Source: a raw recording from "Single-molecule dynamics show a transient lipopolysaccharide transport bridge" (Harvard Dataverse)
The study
The authors label one subunit of the LPS transport machine (LptA, B, C, D or E) in bacteria, inferred to be live Escherichia coli, and film single molecules by TIRF, which lights only the cell side next to the coverslip. These proteins carry LPS from the inner to the outer membrane.

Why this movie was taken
It is one of several uninduced controls (no arabinose) in a dose series labelled 0, 1, 5, 15 and 30. The cells carry arabinose-inducible LptC(G153R), a mutant with disrupted binding to LptA. Yellow to white: labelled LptC, anchored in the inner membrane (dye unknown). Blue: cell bodies from one phase-contrast still taken about 23 s earlier, repeated in every frame and possibly offset. One panel, 150 frames 0.10 s apart, 0 to 15.2 s, the start of a 51 s recording; 30.7 µm crop, 0.080 µm per pixel. No stimulus is recorded. Smoothed, background subtracted, fixed contrast; no bleach or drift correction. Spots can vanish by bleaching, blinking or leaving the lit zone; some may be dye on the glass. Brightness and spot counts cannot be compared between movies.

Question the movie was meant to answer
How do labelled LptC molecules behave over time in cells where the mutant LptC is not induced?

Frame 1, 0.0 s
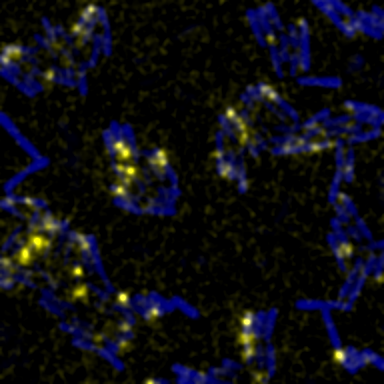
These E. coli export lipopolysaccharide (LPS), the glycolipid of their outer leaflet, through a protein bridge spanning the envelope. From other work, LptB2FG uses ATP to extract LPS from the inner membrane and pass it to LptC, whose single membrane helix sits between LptF and LptG (PMC9972910). LptC hands it to periplasmic LptA, which connects to LptD/E in the outer membrane. An LptC built into a complete bridge should be tethered at both membranes and nearly immobile, whereas LptC outside a bridge, alone or still with LptB2FG, should diffuse in the inner membrane. LptC(G153R), which binds LptA poorly, could disturb that balance by competing for places in the complex; here it is not induced, so this movie gives the baseline, barring leaky expression.

At the start, labelled LptC appears in many cell clusters, both as compact spots and as fainter, extended patches along cell bodies. The patches could be several molecules close together, molecules moving during the exposure, or out-of-focus signal. The signal is uneven: the brightest spots lie in the lower-left and central clusters, with a few equally bright ones in the clump right of the lower-left cells and in bottom-edge cells, while several rods show almost none. This probably reflects differences in labelling or in contact with the lit zone. Very bright spots may contain several molecules, or dye on the glass. One frame cannot separate bridged from free LptC; persistence and movement over the coming seconds will be the test.

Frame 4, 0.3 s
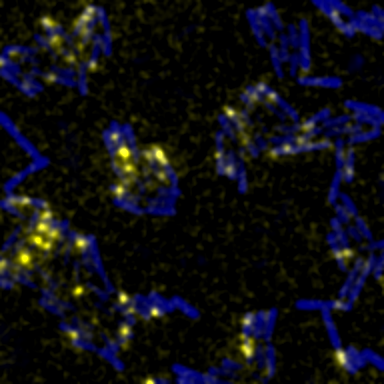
Labelled LptC already separates into signal that holds its place and signal that rearranges within tenths of a second, as expected if some molecules are tethered and others diffuse in the inner membrane. Compact spots persist in the left-hand rods of the central cluster and where the lower-left cluster meets its neighbour. These are candidates for LptC in complete bridges, but 0.3 s is too short to exclude slow diffusion or dye on the glass.

In the crowded lower-left cells, LptC instead changes pattern in every frame. One of its two brightest spots spreads into a dim streak by 0.1 s and is compact again near the same place at 0.3 s, which could be one molecule moving during the exposure or several exchanging places. An inner-membrane protein diffusing at 0.1–0.2 µm²/s, a plausible rate, would cover about 0.3–0.5 µm in this time, enough for such reshaping. Nearby, an isolated spot dims and is gone by 0.2 s while its neighbour stays, through bleaching, blinking or departure; this need not mean a bridge came apart.

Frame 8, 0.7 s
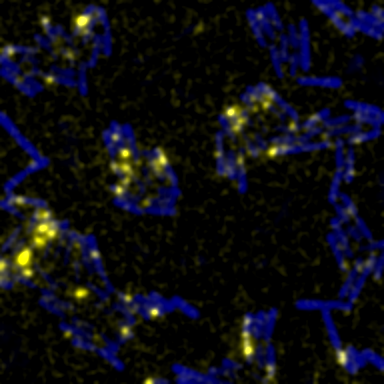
Labelled LptC shows a range of mobility rather than two clean states. In the central cluster, a spot at the lower end of a left-hand rod stays within about 0.1 µm throughout, as expected for LptC tethered in a bridge, although stuck dye would look the same. The isolated spot below the crowded lower-left cells shifts about 0.3 µm. Because the fixed spot did not move with it, this is not stage drift; it probably reflects slow or confined diffusion, roughly 0.05 µm²/s from a single crude estimate.

In the upper-left cluster, signal spread along a rod becomes one bright, compact spot by 0.6 s and remains so at 0.7 s. LptC could have slowed, perhaps by joining a complex, but several molecules overlapping or a dye switching on fit equally well.

At the right edge of the lower-left cluster, a spot brightens at 0.4 s and fades by 0.7 s. The dim spot appearing about 1.4 µm away is probably another molecule: that jump is too fast for ordinary inner-membrane diffusion.

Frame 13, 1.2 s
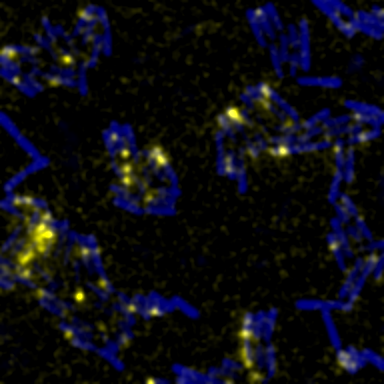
LptC is losing several of its apparent pauses while a smaller set of molecules holds on, so stillness for a few tenths of a second is weak evidence of a bridge. In the upper-left cluster, the compact spot noted at 0.6–0.7 s lasts through 0.8 s, then stretches and weakens along the rod. In the central cluster, the spot at the lower end of the left-hand rod, fixed since the start and my first bridge candidate, weakens at 0.9 s and is gone by 1.0 s. Its place was steady for 0.8 s, so bleaching, blinking or release are all possible. In the right-central cluster's long rod, LptC is lit at two places 1.2 µm apart and then mainly between them, which could be diffusion or several molecules.

By contrast, an upper spot in the central left-hand column and one in the rods right of the lower-left cluster barely move. So does a spot at the upper left of the right-central cluster, in place since the start, which brightens and broadens slightly from 0.7 s, as if more LptC or dye joined it. The isolated spot also stays within about 0.2 µm, favouring confinement over free diffusion at the earlier estimate. One lower-left bright spot weakens sharply between 0.9 and 1.0 s; bleaching, blinking or dispersal could explain it.

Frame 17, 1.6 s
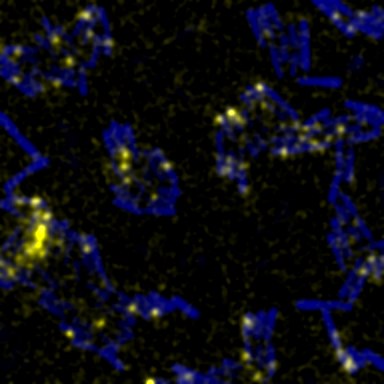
Labelled LptC keeps sorting into a persistent minority and a mobile remainder. The pair in the rods right of the lower-left cluster and the upper left-hand spot in the central cluster hold their places, which strengthens them as bridge candidates. Another spot lower in that column nearly disappears at 1.4 s and is back in place at 1.5 s, so blinking or rapid movement can mimic loss.

The isolated spot stays put at 1.3 s, dims at 1.4 s and is gone by 1.5 s. Its fading in place favours bleaching or blinking, though escape from the lit zone remains possible; its earlier confinement therefore need not have ended by release. The spot about 3 µm away at 1.3 s is another molecule, since both are visible together.

In the right-central cluster, a compact signal stretches along its rod, then weakens as dim spots appear in neighbouring rods. LptC probably dispersed within its own cell membrane; the neighbours' spots must be other molecules.

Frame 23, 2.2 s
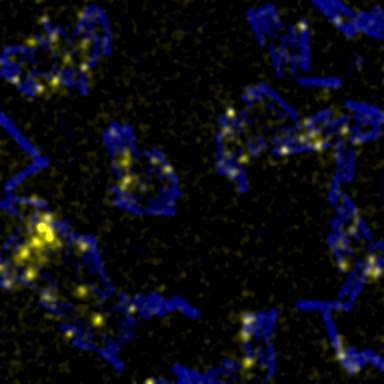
Labelled LptC in the crowded lower-left cells now shows both behaviours side by side. From 1.8 s one bright spot near the cluster's upper edge stays essentially in place through 2.2 s, while signal less than 2 µm away breaks into patches that change with each frame. Tethering within bridges could hold LptC here while neighbours diffuse, but its brightness leaves several molecules or stuck dye possible.

The pair in the rods to the right needs a correction: its left member persists, but the right one is lost by 1.8 s and reappears only briefly near 2.1 s, so it is now a weaker bridge candidate. Below the cluster, a spot vanishes at 1.9 s and returns within about 0.4 µm at 2.0 s. Blinking of a confined molecule is the simplest reading, though replacement by another is possible.

In the upper-left cluster, another spot, compact by 1.8 s, holds to 2.2 s, still too briefly to separate capture from a transient pause.

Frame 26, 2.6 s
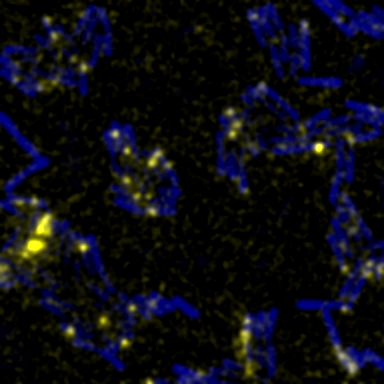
Labelled LptC keeps exchanging short pauses for movement, and two earlier candidates for tethering weaken. In the upper-left cluster, the spot compact since 1.8 s lasts through 2.4 s, then becomes a dim smear along its rod at 2.6 s, which fits a pause better than a lasting bridge. In the central cluster's left-hand column, the upper spot blurs into its close neighbour at 2.2 s; by 2.3 s the neighbour has nearly faded and a compact spot lies about 0.4 µm further up, where it stays to 2.6 s. LptC could have shifted and paused again, or been replaced. The lower spot dims but holds its place.

The lone spot below the lower-left cells lies about 0.5 µm away at 2.3 s, then stays there, suggesting a hop between confined sites, or replacement. In those crowded cells, the upper bright signal persists while patches below it merge into a streak, then a compact blob, so several LptC molecules probably overlap.

LptC in the right-central rod holds one position and brightens as its neighbours fade. Slowing could sharpen its image, but added molecules or a dye switching on fit too.

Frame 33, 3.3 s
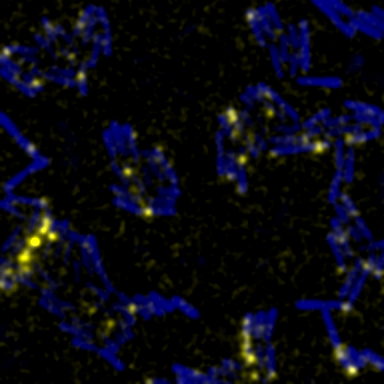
Labelled LptC loses a tethering candidate that lasted only about a second. At the right edge of the lower-left cluster, a spot compact since 2.3 s stays within about 0.1 µm, dims after 2.8 s and is gone at 3.3 s. Fading without escape favours bleaching or blinking over release from a bridge. In the clump just to the right, the left member of the long-lived pair holds still in every frame, now for over two seconds, so bridged LptC or stuck dye remains possible there.

In the crowded lower-left cells, LptC signal disperses from two compact blobs into a diffuse patch, then resolves by 3.3 s into several spots along a diagonal. The upper signal, which I read as possibly tethered, breaks up too, so overlapping mobile molecules now explain it better.

The right-central rod's spot dims and stretches along its rod, then is compact near the same place at 3.2 s. LptC may revisit a confined site, although replacement by another molecule fits equally.

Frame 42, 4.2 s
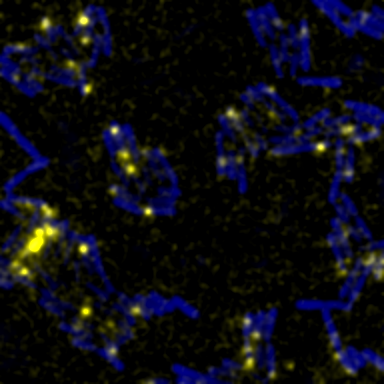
LptC now shows tethered-like and mobile behaviour within one cluster. At the lower rim of the central cluster, a spot stays within about 0.1 µm throughout, as expected for LptC in a complete bridge or for stuck dye. Nearby, signal shifts about 1.7 µm from 3.5 to 4.1 s to the cluster's left edge, most of it in a blurred hop of about 1 µm near 3.7 s. A single-helix membrane protein in E. coli diffuses at 0.05–0.40 µm²/s (PMC4276291), usually under 1 µm in that time, so a second molecule probably takes over during the hop.

At the lower tip of the upper-left cluster, a spot reaches full brightness by 4.1 s without a visible track and stays put. A dye recovering in place, or capture from outside the lit zone, would look like this.

The spot in the clump right of the lower-left cells, which I called still, shifts about 0.3 µm after 4.0 s, weakening both the bridge and stuck-dye readings.

LptC in the right-central rod moves about 0.5 µm and returns, supporting confinement. Around the crowded lower-left cells, two diffuse patches sharpen into compact spots at 4.2 s; slowing or dye switching on could do this, and one frame cannot show capture.

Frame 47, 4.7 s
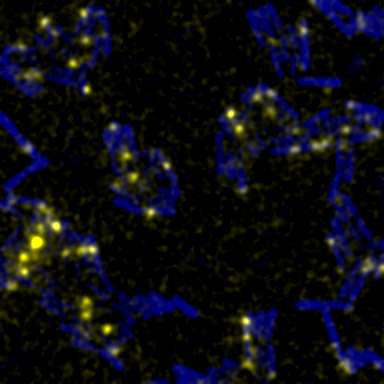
Labelled LptC shows that even its sharpest spots can be crowds. In the lower-left cluster, the two patches that sharpened at 4.2 s do not stay single: one weakens by 4.4 s, becomes a close pair at 4.5 s and spreads into a short row by 4.7 s, while the other holds until about 4.5 s and then resolves into two spots roughly 1 µm apart. This weakens capture into one bridge as the cause of sharpening; overlapping or arriving molecules fit better, though one fast molecule could also blur this way.

The brightest signal in the crowded cells narrows but keeps its place, so several tethered LptC or stuck dye remain possible. The central cluster's rim spot dims at 4.5 s and returns within about 0.2 µm, still a bridge candidate.

In the right-central rod, LptC spreads into a streak again by 4.7 s, so its pause was not lasting capture. An upper-left spot is nearly lost in place after 4.4 s, which favours bleaching or blinking.

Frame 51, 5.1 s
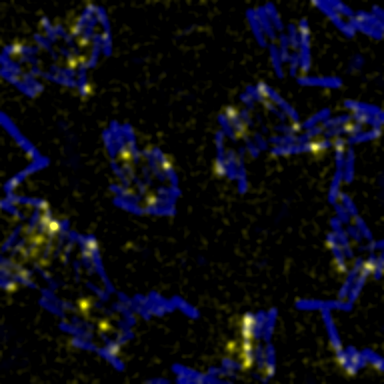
LptC in the crowded lower-left cells loses its brightest signal, weakening the case for a lasting tethered group or dye stuck there. The signal narrows but stays in place through 5.0 s, then collapses to a dim patch by 5.1 s. Bleaching or blinking fits such abrupt loss without a visible track, though LptC dispersing among its neighbours is possible. A spot at the cluster's upper edge stays within about 0.2 µm, so it is now the better bridge candidate there. The upper-left cluster's tip spot, lit since 4.1 s, also holds.

Below, the two LptC spots 1 µm apart blur together and become one by 5.1 s, as expected if mobile molecules overlap or one disappears. Their neighbour nearly vanishes at 4.9 s and is next compact about 0.5 µm away at 5.1 s, through blinking or replacement.

The central cluster's rim spot fades, and the signal at 5.1 s lies about 0.9 µm away, so I downgrade it as a bridge candidate; two spots higher in that cluster hold still. In the bottom-edge cluster, LptC forms a row of four spots about 3.4 µm long, too long for one diffusing molecule in a single exposure; the top one marks a place occupied since the start.

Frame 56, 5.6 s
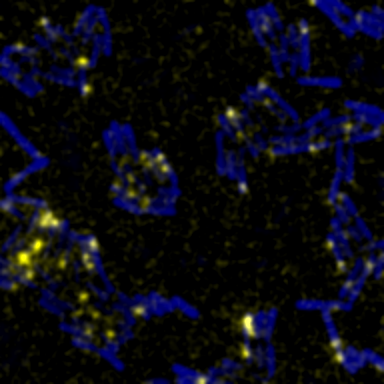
LptC loses more of its apparently tethered molecules, and some losses look like dispersal rather than bleaching. The lone spot below the crowded lower-left cells stays put until 5.3 s, then gives way to a dim streak and scattered spots. LptC probably resumed diffusing in the inner membrane, although bleaching of one molecule beside dim neighbours fits too. The spot at those cells' upper edge holds through 5.5 s but weakens sharply into a patch at 5.6 s, so it is now a weaker bridge candidate.

Among those cells, diffuse LptC signal resolves into two bright spots about 1.5 µm apart, still for only two frames. In the central cluster, one of the two spots I called still is gone by 5.3 s and the other spreads along its rod, so both are downgraded.

By contrast, LptC at the lower tip of the upper-left cluster keeps its place throughout, as expected for a bridge or stuck dye, while a nearby spot stretches and then condenses about 0.7 µm away.

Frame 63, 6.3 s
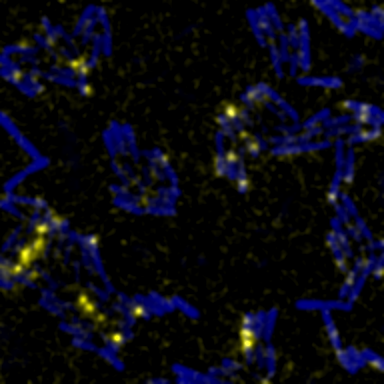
LptC keeps revisiting a few places in the membrane, so loss of compactness does not always mean a bridge has come apart. The pair I gave only two frames in the crowded lower-left cells blurs into streaks at 5.9 s, then returns near the same two places, still about 1.5 µm apart. Tethered LptC with mobile molecules passing through explains this best, though confined diffusion, exchange or stuck dye also fit.

In the right-central cluster, the upper-left spot barely moves and has been lit there since the start, making it the most persistent bridge candidate so far; one at a lower rod tip wanders by about 0.4 µm and is less convincing. In the clump right of the lower-left cells, a spot is lit again after about a second of darkness, roughly 0.5 µm from the earlier place, so a different molecule or a loosely confined one fits better than a bridge.

Below the crowded cells, LptC forms a row over 4 µm long by 6.1 s, necessarily several molecules; its far end holds only 0.2 s. The central cluster has lost most of its LptC signal by 6.1 s, probably through bleaching, blinking or dispersal into blur. An upper-left spot disappears, then two appear nearby, so identity is uncertain.

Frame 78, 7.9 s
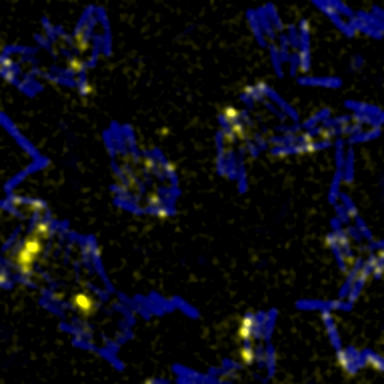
LptC pauses longest at a few places, while mobile molecules come and go around them. The tip spot in the upper-left cluster has held since 4.1 s within about 0.1 µm and at steady brightness, making it the cleanest bridge candidate; the brighter right-central and bottom-edge sites have lasted longer but probably hold several molecules. Below the crowded lower-left cells, one LptC of the row stays within about 0.4 µm while a neighbour less than 1 µm away disappears and returns. At 7.9 s the spot is brighter and elongated, so probably two or more molecules overlap rather than one being newly captured.

In the crowded cells, LptC blurs into a 3.4 µm streak at 6.8 s, then occupies three places from 7.1 to 7.5 s, two matching those at 6.3 s; recurring confinement or tethering fits.

The clump spot fades by 6.6 s and the right-central rod-tip spot by 7.1 s, weakening both. LptC reappears in the central cluster, so permanent bleaching cannot explain all its earlier loss. A spot outside any visible cell holds at 6.5–6.8 s, so glass-bound dye probably can mimic brief tethering.

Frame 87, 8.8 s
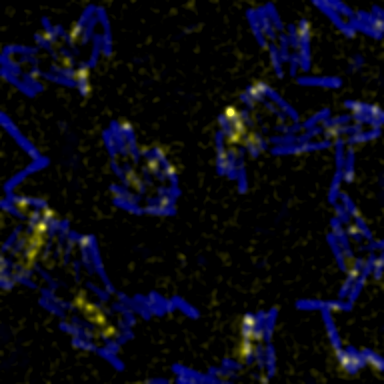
LptC confirms that the brightest spot below the crowded lower-left cells was a group. It narrows and gains a neighbour about 1 µm away by 8.2 s, then becomes a dimmer row of several spots about 3.4 µm long by 8.8 s, too long for one diffusing molecule. Dispersal fits, though bleaching among molecules already there could add to it.

In the crowded cells, the main LptC signal merges, stretches, recondenses and finally thins into a streak, while a spot at its upper end stays within about 0.1 µm in every frame. A right-central spot is equally fixed as signal beside it stretches and contracts. Both are good bridge candidates, or stuck dye, amid mobile LptC.

The upper-left tip spot flickers at 8.6 s, recovers to full brightness at 8.7 s and drops to about 60% at 8.8 s without moving. A spot 1.3 µm up the rod brightens too, but both are bright at 8.7 s, so it is another molecule rather than LptC released from the tip. Bleaching or blinking of one of two dyes at the tip explains the drop better. The central rim spot is gone by 8.4 s.

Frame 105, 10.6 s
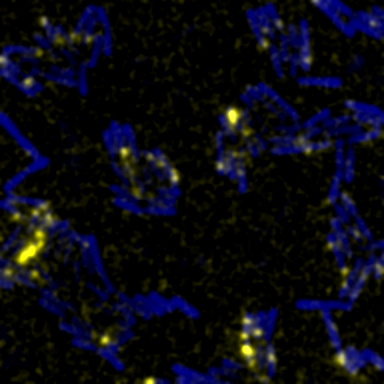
LptC keeps a few fixed sites while its neighbours spread and regroup. In the right-central cluster, the spot I called fixed stays within about 0.4 µm, dims near 9.7 s, then brightens and broadens by 10.6 s. It remains a bridge candidate, though LptC joining it, a dye recovering, or several stuck dyes would also fit.

The crowded lower-left cells go the other way: LptC breaks into scattered spots by 9.7–10.0 s, then forms a bright streak about 2 µm long by 10.6 s. Several mobile molecules overlapping explains this better than capture. The spot fixed at their upper end at 8.8 s is lost by 9.1 s and only reappears nearby at 10.0 s, so it is a weaker candidate.

Below, the row of four or more LptC spots falls to one by 9.7 s, through bleaching, blinking or dispersal. The spot there at 10.6 s lies 1.2 µm from the one at 10.3 s, and both were visible together at 10.4 s, so it is a different molecule. In the bottom-edge cluster, two spots 2.3 µm apart persist, but the upper weakens after 10.0 s. The upper-left tip stays in place at roughly half to two-thirds brightness until about 9.9 s, then goes dark; with the earlier drop, this stepwise loss suits bleaching of two dyes better than escape.

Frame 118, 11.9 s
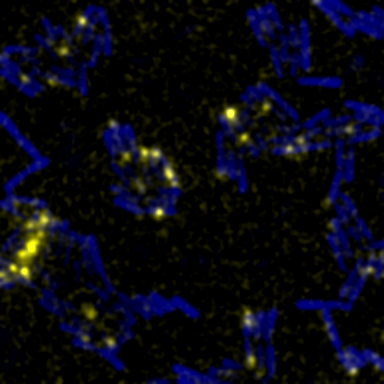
LptC at the fixed right-central site keeps its place within about 0.3 µm throughout, and its broadened signal narrows again by 11.9 s. The extra signal at 10.6 s was therefore probably transient overlap; a bridge is still the leading reading, with stuck dye possible.

In the crowded lower-left cells, the streak condenses at 10.8 s and then breaks into a row of spots about 4 µm long, confirming that several LptC molecules overlapped. Two spots in the row, about 2 µm apart, stay nearly in place from 11.5 to 11.9 s as signal above them brightens and fades, which fits brief confinement among mobile molecules.

Below, a lone spot about 1 µm from the earlier one holds from 10.7 to 11.1 s, when a second lights up 1.3 µm away near the earlier place; at 11.2 s only the second remains. Since both are visible together, this is exchange of molecules, not one LptC travelling back.

In the bottom-edge cluster, the lower spot dims and creeps 0.9 µm, unlike bridged LptC. The upper spot, which I called weakening, recovers in place. Central-cluster LptC signal also recovers, including a lower-rim spot holding since 11.2 s.

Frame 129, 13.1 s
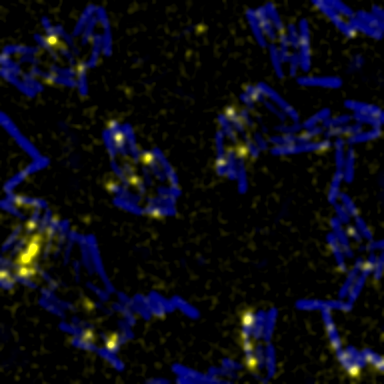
LptC is held most firmly at two sites, while the favoured right-central site weakens. In the crowded lower-left cells, the lower of the two spots I noted from 11.5 s stays within about 0.1 µm as signal at the cluster's upper edge flares at 12.1 s and fades. In the bottom-edge cluster, the upper spot also keeps its place, dimming at 12.6 s and recovering, while signal below it changes position. Both fit LptC in bridges.

The right-central site keeps its position but dims from 12.4 s. Loss of one fluorophore from a group, or blinking, explains this better than release of a single LptC.

A faint spot outside any visible cell recurs at one place. It is probably blinking dye on the glass, so in-place recovery cannot prove a bridge.

The central lower-rim spot fluctuates and shifts about 0.6 µm, so I downgrade it. In the upper-left cluster, LptC signal sharpens and holds from 12.4 s, as yet indistinguishable from a pause.

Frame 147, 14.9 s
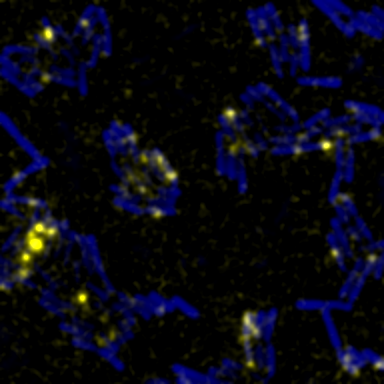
LptC again stays longest at a few membrane sites, and the right-central site I said was weakening has to be reinstated. It holds within about 0.1 µm from 13.1 to 14.9 s and is bright again, so its dimming was fluctuation, not lasting release. In the crowded lower-left cells, a spot midway along the row is equally fixed, while LptC signal at the row's lower end wanders about 1 µm. Bridge tethering amid free molecules fits, with stuck dye still possible.

The upper bottom-edge spot also keeps its place within about 0.2 µm. What lengthens its signal from 14.0 s is a separate spot about 1.1 µm along the rod, which brightens, stays distinct at 14.6 s and spreads by 14.9 s. Mobile LptC pausing beside an occupied site fits best. The upper-left signal drifts about 0.6 µm and dims before it is bright again at 14.9 s, suggesting loose confinement or replacement. Below the crowded cells, one spot appears at 14.6 s and sharpens, too late to call capture.

The off-cell spot fades in place by 14.0 s, supporting glass-bound dye. With the mutant uninduced, LptC still shows a broad mix of persistence and movement.

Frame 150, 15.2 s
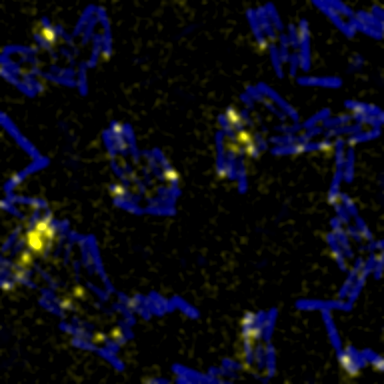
LptC ends this stretch with its two most persistent sites still occupied. In the right-central cluster the upper-left site stays lit, though from 15.0 s a second spot brightens about 0.5 µm along the rod and outshines it at 15.2 s, so extra LptC beside it explains the lengthening better than release. The upper bottom-edge site also stays in place. On the lower right-central rod, a spot dims in place by 15.1 s, through bleaching or blinking. Between the two, diffuse LptC signal sharpens at 15.1 s, but the brightest point then lies about 1 µm away. That is too far for ordinary inner-membrane diffusion in 0.1 s, so different molecules are probably dominating.

Below the crowded lower-left cells, the late-sharpening spot dims and shifts about 0.5 µm by 15.2 s while a second lights up 1.4 µm from it, arguing against stable capture. The upper-left spot and the central cluster's right-edge spot stay within about 0.2 µm, as bridged LptC would, but several molecules or stuck dye fit too. At the central cluster's left edge, a spot lights up for 0.2 s at the very place held from 0 to 0.8 s, another case of a site being revisited. Without mutant induction, LptC thus mixes brief pauses, mobility and a few longer-lived sites.

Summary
LptC sits in the inner membrane and, from other work, passes LPS to LptA in a bridge to the outer membrane. Bridged LptC should barely move; unbridged LptC should diffuse.

From 0 to 0.7 s, labelled LptC already showed fixed spots, slowly shifting spots and streaks that changed every frame. Many early candidates for bridges then failed: the central left-hand tip spot was lost by 1.0 s, an upper-left spot stretched at 2.6 s, one at the right edge of the lower-left cells faded in place by 3.3 s, and bright lower-left signals broke into several spots (4.7 and 8.8 s). Two places never emptied in 15.2 s: the upper-left site of the right-central cluster and the upper end of the bottom-edge cluster. Both fluctuated, and their peaks stayed mostly within 0.2 µm. A third, the upper-left cluster's tip, switched on by 4.1 s, stayed within about 0.1 µm at steady brightness to 8.7 s, dropped to about 60% and went dark after 9.9 s, as if two dyes bleached in turn.

Throughout, mobile or overlapping LptC reshaped the signal around such sites. Signal over the cells fell by about a third, unevenly: most in the upper-left cluster and right-central rods, little in the crowded lower-left and bottom-edge cells. The central cluster nearly emptied at 6–7 s and partly recovered, so bleaching is only part of the change.

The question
The movie answers this partly. Without induced mutant, labelled LptC behaves as a mixture: rapid rearrangement (0–0.3 s, 4.7 s, 10.6–11.9 s), short pauses (0.6–1.2 s, 1.8–2.6 s), and a few sites held for seconds (clump, 1.1–4.0 s; upper-left tip, 4.1–8.7 s) or throughout. Of bright spots, about 55% had one within 0.2 µm a frame later, 20% a second later and 11% five seconds later; the last includes the two permanent sites and chance overlap. That fits a bridged minority among free molecules, but does not prove it. Crowding hides identities, blinking and bleaching mimic departure, and off-cell spots (6.5–6.8 s, and one fading by 14.0 s) show that dye on glass can mimic tethering. I cannot give a bridged fraction or lifetime, or say what the mutant does; that needs tracking across the induced movies.

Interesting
1. Two LptC sites, the right-central one and the upper end of the bottom-edge cluster, stay occupied in every frame while LptC signal comes and goes within 1 µm. Two other uninduced movies had no site lit in over 80% of frames by the same measure, so such sites are not a constant feature. They could be preferred places for bridges, long-lived groups or stuck dye. Sure of the persistence, unsure of the cause. Test: co-image LptD, and compare with unlabelled cells given dye.

2. LptC signal is concentrated in some cells, especially the crowded lower-left ones, while some rods stay almost dark. Cells may differ in LptC level, labelling or contact with the lit zone. Sure of the difference, not its origin. Test: whole-cell imaging with a second membrane marker.

3. Some LptC signal wanders or returns within about 0.3–1 µm, between fixed and free (right-central rod, 4.2 s; upper-left, 14.9 s), and the central left-hand tip is lit at 0–0.8, 14.3 and 15.1 s. Partial complexes or confined zones could do this, as could exchange of molecules. Low confidence. Test: sparse labelling and faster tracking, with LptB2FG depleted or LptA binding blocked.

